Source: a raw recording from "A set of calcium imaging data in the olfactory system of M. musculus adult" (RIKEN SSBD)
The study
The authors use in vivo two-photon GCaMP imaging at several stages of the adult mouse olfactory system (sensory neurons, their axon terminals in glomeruli, mitral/tufted cells) to compare activity during nasal airflow and during odors at several dilutions.

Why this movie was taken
It is one trial of a concentration series with odor mixtures and blanks. The mouse is tracheotomized, with artificial sniffing at one cycle per 0.6 s (inferred). GCaMP3 reports calcium in mitral/tufted cells, inferred to be dendrites in glomeruli. The odor is a mixture containing benzaldehyde, 1:100 (read from the file label; proportions unknown). Stimulus times are not recorded; onset at about 55 s is inferred from sampled trials of the series, and the end is unknown. Both panels show the same 509 x 24 µm strip, 0.66 µm per pixel, enlarged 3x. Top: fluorescence (gray, lightly smoothed). Bottom: dF/F against the mean of 48-53 s, blurred by 4 µm: black no change, red +30%, yellow +80%, white +150% or more, blue -25%, cyan -50%. There are 207 frames, 0.106 s apart, each the mean of 3 scans, covering 48.0-69.8 s of a 73 s recording. Motion, bleaching and detector offset are not corrected. The narrow strip shows only part of the tissue.

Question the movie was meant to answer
Does the calcium signal along the strip change around the time of the odor, and if so where, when and in which direction?

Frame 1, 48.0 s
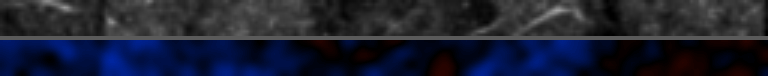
Mitral and tufted cells, the output neurons of the olfactory bulb, each send an apical dendrite into a glomerulus, where its tuft receives glutamate from sensory axons that typically share one odorant receptor. Work elsewhere shows that periglomerular and short-axon cells shape this input with inhibition, so an odor can excite some glomeruli and suppress others. Nasal airflow alone can also drive sensory neurons, partly through their mechanosensitivity, giving many output neurons a rhythm locked to sniffing. Here artificial sniffing sets that rhythm, and the benzaldehyde mixture, expected near 55 s, will test how odor changes it.

The tissue is now in its pre-odor state. GCaMP3 shows finely textured patches, probably glomerular neuropil filled with dendritic tufts, and a few bright thin processes that are likely dendrites. The dark gaps between them may be vessels or tissue with few labelled dendrites. Calcium is modestly below its own pre-odor mean in several patches, including around the long bright process, while the neuropil at the far end sits near or slightly above its mean. This unevenness could be a trough in the sniff cycle, spontaneous activity, noise or slight movement; a single frame cannot separate them.

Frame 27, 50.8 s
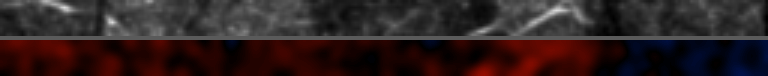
The glomerular neuropil is already cycling with the artificial sniffs before any odor, so mitral and tufted dendrites are probably being driven by airflow. The low calcium at 48.0 s was a trough of this cycle: the whole strip has peaked near 48.3, 49.0, 49.5, 50.1 and 50.8 s, about 0.6 s apart, swinging only some 4-7% to either side of its mean. Each inhalation would push sensory axons to release glutamate, and GCaMP3's slow decay would blunt the resulting calcium swings. Elsewhere, airflow alone activates about half of glomeruli in sensory axons and more among mitral cell dendrites (PMC13116878).

The patches rise and fall almost together, within one frame of each other, but not equally. The neuropil around the long dendrite-like process peaked at about 15% near 50.2 s, twice as high as its neighbours, and decayed more slowly, while the far-end neuropil remains slightly low now. Glomeruli probably differ in airflow sensitivity, although slight movement could contribute. No sustained change has appeared, so these modest swings set the background against which the odor must be judged.

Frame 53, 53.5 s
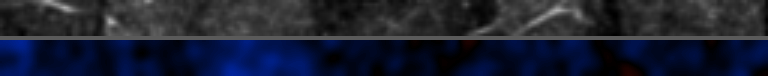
Mitral and tufted cell dendrites are still cycling in their pre-odor state, probably driven by repeated airflow onto sensory axons. Dendritic calcium has peaked near 51.3, 51.9, 52.5 and 53.1 s and now sits in the next trough, so the rhythm keeps its 0.6 s period and each swing stays within about 10% of the mean in most patches. The patches still peak nearly in phase, as expected if one air stroke reaches all of their sensory neurons together.

The size of the peaks drifts between patches. The far-end neuropil, weak at 50.8 s, made the strongest peak at 52.6 s, about 12%, while the tissue around the long process passed through a slow dip, reaching about 14% below its mean at 52.2 s, before its peaks recovered to about 5%. Sensory drive or local inhibition probably varies slowly and separately in each glomerulus; slight movement of the bright process could also contribute. Nothing has settled at a new level, so the present low is a sniff trough and not odor suppression.

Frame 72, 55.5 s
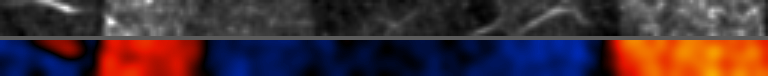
Two glomeruli have begun a strong excitatory response, almost certainly to the odor. Calcium in the far-end mitral and tufted dendrites started up at 55.4 s and averages about 50% now; the patch near the opposite end followed within 0.1 s and has reached about 27%, both well above any pre-odor swing. A thin dendrite-like process beyond that patch rose weakly while the neuropil around it stayed low. Odor-bound receptors in their sensory axons' parent cells are probably driving glutamate release into these tufts. The nearer response stops sharply inside neuropil that had looked continuous, revealing a likely glomerular border; movement would not produce such patchwise increases.

The neuropil between the responders, and that around the thin process, has meanwhile missed its sniff peak. After regular peaks at 53.8, 54.3 and 54.9 s it was due to be high again now, but it remains about 4-12% below its mean, lowest around the long process. Lateral inhibition or reduced sensory input could explain this, as could altered airflow; one missed peak does not establish suppression.

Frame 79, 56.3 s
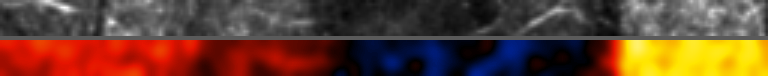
A second drive, about one sniff after the first, has reached the two excited glomeruli. Calcium in their mitral and tufted tufts dipped slightly at 55.7 s, then stepped up by 56.0 s, to roughly 90% in the far end and 50% in the nearer patch. The far end is still near 80% while the nearer patch has slipped back below 30%. Each inhalation probably renews glutamate release, and GCaMP3's slow decay lets strong responses sum.

The rest of the strip was first suppressed. From 55.4 to 56.0 s the patch across the border, the neuropil beyond it and the tissue around the long process lost their sniff peak and sank to about 16%, 8% and 20% below their means, deeper than any pre-odor trough. So broad a fall beside two excited glomeruli fits lateral inhibition, odor that quiets some sensory axons, or altered airflow.

Some of this tissue then joined the excitation. The neuropil around the thin process, low until 56.0 s, jumped to nearly 30% by 56.3 s, and the patch across the border swung from its low to about 15% above its mean, more than a sniff peak. Less sensitive receptors or early inhibition could delay them. The long-process neuropil recovered only to just below its mean.

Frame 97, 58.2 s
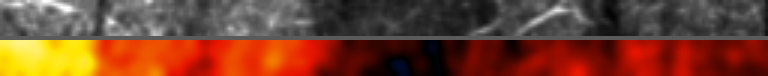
The odor response is now splitting into two sniff-locked groups. Calcium in the first-excited near patch peaks at 56.7, 57.2 and 57.8 s, nearly in step with the far end, while the patch across the border and the neuropil around the thin process peak about half a cycle later, near 56.9, 57.5 and 58.1 s. Before the odor all of them peaked together; the first pair now fires about 0.1 s earlier in the cycle and the second about 0.2 s later. The opposite swings across one sharp border support separate glomeruli and argue against movement. Different receptor sensitivities or local inhibition probably set their phase, with 0.1 s frames limiting its precision.

Far-end peaks decline from about 90% to 55% and troughs from 50% to below 20%, while the thin-process neuropil climbs to about 90%. Receptor adaptation or presynaptic inhibition could weaken the far end; the opposite trend argues against simple odor loss.

The rise across the border was a real response, now peaking near 40%. The long-process neuropil was at its lowest at 55.8 s and still about 10% low at 56.5 s, then climbed above its mean, with peaks near 25% at 57.4 and 58.0 s. Its early suppression therefore lasted only about a second. The tissue between it and the patch across the border has barely risen.

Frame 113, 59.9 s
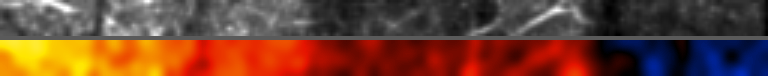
The far-end glomerulus has passed from excitation into mild suppression while its neighbours keep responding. Calcium in its mitral and tufted tufts made one last peak of about 25% at 58.4 s, then fell without another sniff peak, crossing its pre-odor mean near 59.1 s and settling about 5-7% below it by 59.5-59.9 s. The lost rhythm is stronger evidence than the small deficit: its pre-odor swing of about 5% has disappeared. Receptor adaptation to the odor alone should return it toward baseline cycling, so airflow-driven input has probably been cut too, by presynaptic inhibition or desensitized sensory neurons, although an afterhyperpolarization is possible. In other work, calcium suppression in mitral and tufted cells nearly always came with reduced glutamate input (PMC8059884). Bleaching or focus drift would not erase one patch's rhythm.

The first-excited patch still peaks near 75% (58.5, 59.0, 59.6 s), alternating with the patch across the border and the thin-process neuropil (58.8, 59.3, 59.9 s), whose own peaks stay near 90%. The long-process neuropil peaks near 20%, between the two groups. The tissue just beside it has begun to climb slowly, from about 5% to 16%. Odor delivery therefore probably continues.

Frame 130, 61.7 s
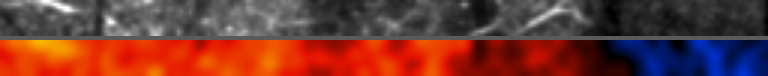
The glomerular network is turning a corner, probably because odor delivery is ending. A glomerulus, or group of them, between the patch across the border and the long process has been creeping up for about three seconds; its calcium lay near 10-15% at the 60.2 and 60.7 s troughs, then rose steeply from about 20% at 61.3 s to 33% now, locally over 40%. The rise ends abruptly before the long-process neuropil, which keeps swinging between about 5% and 20%, so shared movement is unlikely.

The early responders weaken at the same moment. First-excited patch peaks fell from about 75% at 60.1 s to 50% at 61.4 s, and thin-process peaks from 85% to 60%, with both rhythms becoming irregular. Adaptation or inhibition could contribute. In weaker valeraldehyde trials on this strip, however, the same late tissue is held low and then jumps at 61.5-62 s with little prior excitation around it. An odor-off response, perhaps release from inhibition, therefore explains the late rise better than slow odor build-up, although the valve time is not recorded; mitral cells occasionally show off-responses elsewhere (PMC4219419).

The far end stays about 10% low without a rhythm, so its suppression is sustained.

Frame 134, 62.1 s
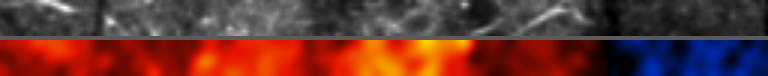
The late-recruited glomerulus, or group, beside the long process is now the most active tissue in the strip. Calcium in its mitral and tufted dendrites held near 33% to 61.8 s, then climbed without a visible trough to an average of about 47%, reaching roughly 60% locally. Its neighbour around the long process fell to about its mean at 61.9 s and recovered to nearly 15% by 62.1 s. Airflow therefore still appears to pace the tissue, and the late rise is more than a shared sniff peak or movement.

The first-excited patch made only a weak peak of about 40% near 61.8 s and has dropped below 20%, and the thin-process neuropil has fallen from over 40% to about 20%. The patch across the border dipped only slightly and is near 30%. The peaks of the early responders have lost their regular spacing, as if the odor-set timing of their drive were breaking down. Early responders fading as a late one grows fits an odor-off rebound or release from lateral inhibition; slow-building input to a less sensitive glomerulus is now less likely. The far end stays suppressed by about 10%, showing that any release is local.

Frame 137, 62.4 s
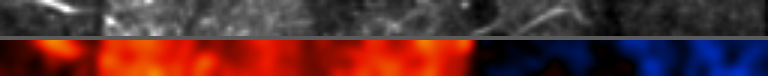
Sniff-locked drive still reaches the glomeruli in two alternating phases, and the late-recruited tissue now cycles with the patch across the border. Calcium in the first-excited patch stayed near 20% at 62.2 s, then jumped to 37% within one frame. This fits a fresh burst of sensory input. Meanwhile the late-recruited tufts fell from about 47% to 32%, the patch across the border sagged to just above 20%, and the long-process neuropil sank just below its mean. The late response is therefore paced by sniffing too. Pacing alone does not show continuing odor, because airflow drove the same rhythm before the odor came.

The first-excited patch now peaks later in the cycle than it did during its strongest response, when it led the pre-odor rhythm. Its sensory input may be weaker and slower to build, or its tufts may be held back until inhibition wanes.

The neuropil around the thin process dropped to below 10%, yet the process itself rose to nearly 50% with the first-excited patch. It may be a dendrite of a cell driven in that phase, rather than part of the surrounding glomerulus. The far end remains suppressed by about 10%.

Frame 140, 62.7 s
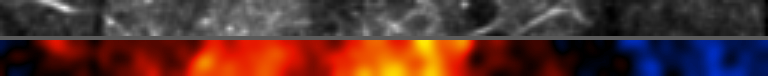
The late-recruited tissue has received another sniff-locked drive, about 0.6 s after its last peak. Calcium in its mitral and tufted tufts climbed from about 32% at 62.4 s to 50%, locally 70%. This is close to the previous peak, so recruitment is a repeating response that may be levelling off. An odor-off rebound or disinhibition would be paced in just this way, because airflow continues to drive the tissue each cycle; repetition does not require odor to be present.

The patch across the border rose to about 30% while the first-excited patch fell from nearly 40% to below 15% in 0.3 s. So brief a transient implies that its drive ends well before the next inhalation. Long-process neuropil recovered only to just above its mean.

The thin-process neuropil, formerly in the later group, slid to about its mean as that group rose. It has therefore missed this cycle, probably because its odor drive has ended, or through adaptation or inhibition. The thin process itself declined with the first-excited patch, supporting a separate source of drive. Far-end suppression persists at about 10%.

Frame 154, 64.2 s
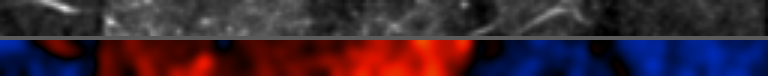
The early odor-excited glomeruli are winding down while the late-recruited tissue holds its level. First-excited patch peaks fell from about 30% at 62.9 s to 18% at 63.6 s and 13% now, so each sniff is delivering less effective drive. The patch across the border weakened too, from 30% at 62.7 s to about 22% at 63.9 s. A small bright spot at the border decayed more slowly.

The late-recruited tufts still peak with every sniff, at about 45% near 63.3 s and 42% near 63.9 s, with troughs of 30-35%; their present 25% is another trough. Their response has thus nearly levelled off. Fading odor input would explain the early responders, but something else must maintain the late tissue, such as disinhibition or after-odor firing.

Thin-process neuropil slid from its mean at 62.9 s to about 7% below it, so it passed from excitation into slight suppression, as the far end did earlier. The long-process neuropil keeps a normal-sized sniff rhythm, between about 4% above and 10% below its mean; the blank trial drifts downward here, so its lower average need not be suppression. Far-end suppression is about 12% and still without rhythm.

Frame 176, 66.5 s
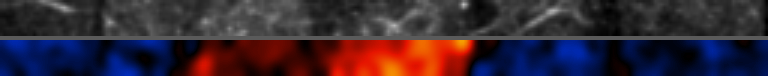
The first-excited glomerulus has now followed the far-end and thin-process neuropil from excitation into mild suppression. Calcium in its mitral and tufted tufts fell below the pre-odor mean by 64.9 s, rose only to about 3% at 65.4 s, then stayed up to about 8% low, with no clear peak at 66.5 s, when its rhythm predicts one. The nearby thin process also lost its small excess. Waning odor drive could end the excitation, but a deficit with a fading rhythm suggests lingering inhibition or desensitized airflow input. Bleaching is an unlikely sole cause, since this patch does not decline in the blank trial.

The late-recruited tufts peaked at about 40-45% near 64.5, 65.1 and 65.7 s and still hold about 35%. The patch across the border and long-process neuropil peak at nearly the same times, in the phase all patches shared before the odor, so airflow still paces this group. Disinhibition or prolonged after-odor firing could maintain the late response.

Far-end suppression eased from about 13% to 5%, and tiny sniff-spaced steps have reappeared near 66.0 and 66.6 s. This is probably early recovery, which bleaching alone cannot produce.

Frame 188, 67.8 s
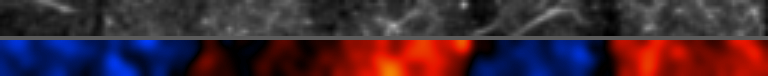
The far-end glomerulus has broken out of suppression and is firing with the sniffs again. Calcium in its mitral and tufted tufts was still about 8% low at 66.9-67.0 s, then rose to about 8% above the pre-odor mean by 67.2 s, sagged to the mean, and jumped to about 22% by 67.8 s, locally over 30%. Its recovery is thus a series of pulses, each larger than the last, rather than a steady climb. Steps 0.6 s apart point to sensory input from successive inhalations, probably as inhibition lifts or airflow sensitivity returns. A post-inhibitory rebound or odor-off response could amplify them; renewed odor drive is also possible.

The pulses do not simply restore the pre-odor rhythm. They fall nearly half a cycle later than this patch's airflow peaks did before the odor.

This release is local. The first-excited patch and thin-process neuropil stay about 10% low, though the far end is stepping at the times the first-excited patch's late rhythm predicts.

The late-recruited tufts swing between about 27% and 45%. They, the patch across the border and, weakly, the long-process neuropil peak near 66.9 and 67.5 s, so two phases persist.

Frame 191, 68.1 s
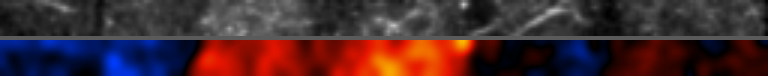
The later-phase glomeruli have received their next sniff-locked drive, just as the far end falls out of its own peak. In the patch across the border, calcium in the mitral and tufted tufts rose from just above its pre-odor mean at 67.8 s to about 20% by 68.1 s. Long-process neuropil recovered from about 10% low to near its mean. The far end dropped from about 22% to 6%, so its recent firing is a brief pulse per inhalation rather than a settled climb, and each pulse probably ends well before the next.

The late-recruited tufts rose from about 27% to 38%. Their response looks like a sustained elevation with a sniff ripple little larger than before the odor, whereas the patch across the border starts near its mean and may be largely back to airflow-driven cycling.

The first-excited patch stays about 10% low and has almost no rhythm, although it cycled clearly before the odor. Thin-process neuropil is nearly as low but keeps a weak ripple. Inhibition or desensitized input probably still holds them; the loss of rhythm cannot come from bleaching.

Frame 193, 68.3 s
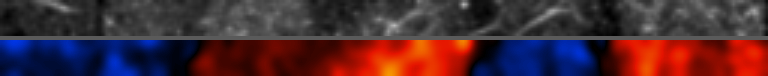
The far-end glomerulus has received a third strong sniff-locked drive, while the later-phase glomeruli fall out of theirs. Calcium in its mitral and tufted tufts climbed from about 6% at 68.1 s through 15% to roughly 26%, locally near 40%, within 0.2 s. Steps near 67.2, 67.8 and now 68.3 s match the 0.6 s cycle. This pulse already exceeds the last, so a single rebound spike is unlikely. Repeated airflow input onto tufts released from inhibition explains it better, though renewed odor drive or an after-odor response paced by sniffing remains possible.

The patch across the border fell from about 20% to 10%, and the long-process neuropil sank from near its mean to about 10% below. Their opposite swing argues against shared movement. The late-recruited tufts lost only a little and still hold about 32%, supporting a sustained elevation beneath a small ripple.

The first-excited patch and thin-process neuropil remain about 10% low, so recovery is still specific to the far end.

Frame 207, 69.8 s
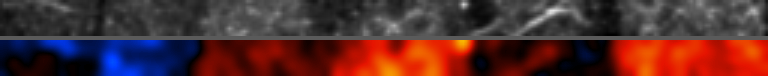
The far-end glomerulus is strengthening with each inhalation. Calcium in its mitral and tufted tufts peaked at about 26% near 68.4 s, 40% at 69.0 s and 50%, locally 65%, at 69.6 s, with troughs rising from about 12% at 68.6 s to 20% at 69.3 s. These peaks exceed its pre-odor swings and come about 0.25 s later in the cycle, so simple release of airflow input from inhibition, which I favored, now looks insufficient. A sniff-paced after-odor rebound, enhanced sensory release or renewed odor drive could add to it.

The opposite-phase group persists: the patch across the border and long-process neuropil peaked near 68.7 s and again at 69.3 s, at about 20% and 14%, fell as the far end peaked, and are rising once more now. Thin-process neuropil reached its mean at 69.3 s and again comes near it at 69.8 s, hinting that its suppression is easing in the phase it had before the odor. The first-excited patch remains about 12% low, and the late-recruited tufts swing between about 30% and 40%. The recording therefore ends before the network returns to its pre-odor state.

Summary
Sensory axons, driven by airflow and odor, excite mitral and tufted cell tufts in glomeruli, while local interneurons probably limit that drive. From 48.0 to about 55.2 s, dendritic calcium cycled every 0.6 s in all patches nearly together, mostly within 10% of its mean. Between 55.4 and 55.5 s the far-end glomerulus and the first-excited patch rose abruptly, reaching about 90% and 50% by 56.0 s, while the tissue between them lost its sniff peaks and sank up to 20%. The thin-process neuropil and the patch across the border joined by 56.3 s and cycled half a cycle out of step.

The far end lost its rhythm and fell below its pre-odor mean near 59.1 s. Tissue beside the long process crept up, then rose steeply from 61.3 s to about 47% at 62.1 s and still swung between 30% and 40% at the end. Thin-process neuropil dropped below its mean by about 63 s and the first-excited patch by 64.9 s. From 67.2 s the far end resumed growing sniff-paced peaks, reaching about 50% at 69.6 s.

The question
Largely yes. Calcium changes sharply at 55.4-55.5 s: up in the far end and first-excited patch, down between them until about 56 s, then up in two neighbours by 56.3 s. A second turning point comes near 61.3-62 s, when the early responders decline and the late tissue rises. Valeraldehyde trials on this strip turn at the same two times, even when weak; the blank has no comparable onset, only one briefly larger sniff peak near 61.6 s. The odor probably ended near 61 s, so later changes are probably after-responses. At 66.5 s the first-excited patch is low; at 69.8 s the far end is high again. Patchwise, opposite changes argue against shared movement. The valve times are unrecorded, and one trial cannot give reliability. The 5-12% deficits in the first-excited, thin-process and far-end tissue come mostly with lost rhythm and exceed the blank's drift there; the long-process tissue drifts in the blank, so its late lows are uncertain.

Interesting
1. Patches that peak together before the odor separate to about half a sniff apart across a sharp border (56.7-58.2 s). After 61.5 s the first-excited patch moves from leading its pre-odor phase to lagging it, and the far end returns lagging too. Glomeruli may carry stimulus information in sniff phase. I am confident of the shifts, less of their exact size. Faster imaging with recorded airflow, and altered sniff rates, would test it.

2. The far end goes from excitation to suppression to growing sniff-paced peaks. In other work, calcium suppression in these cells usually accompanies reduced glutamate input (PMC8059884), so desensitized or presynaptically inhibited sensory axons are plausible. The sequence is clear, the mechanism uncertain. Repeated trials with valve times, sensory-axon imaging and GABA receptor block would separate these.

3. One region is recruited about six seconds late, and its elevation outlasts the early responses. Because weak valeraldehyde evokes a rise there at the same time after initial suppression, an odor-off rebound is more likely than slow odor build-up. I am confident it is late, but unsure whether it is one glomerulus. Varying odor duration, measuring odor concentration at the nose and imaging a wider field would test this.

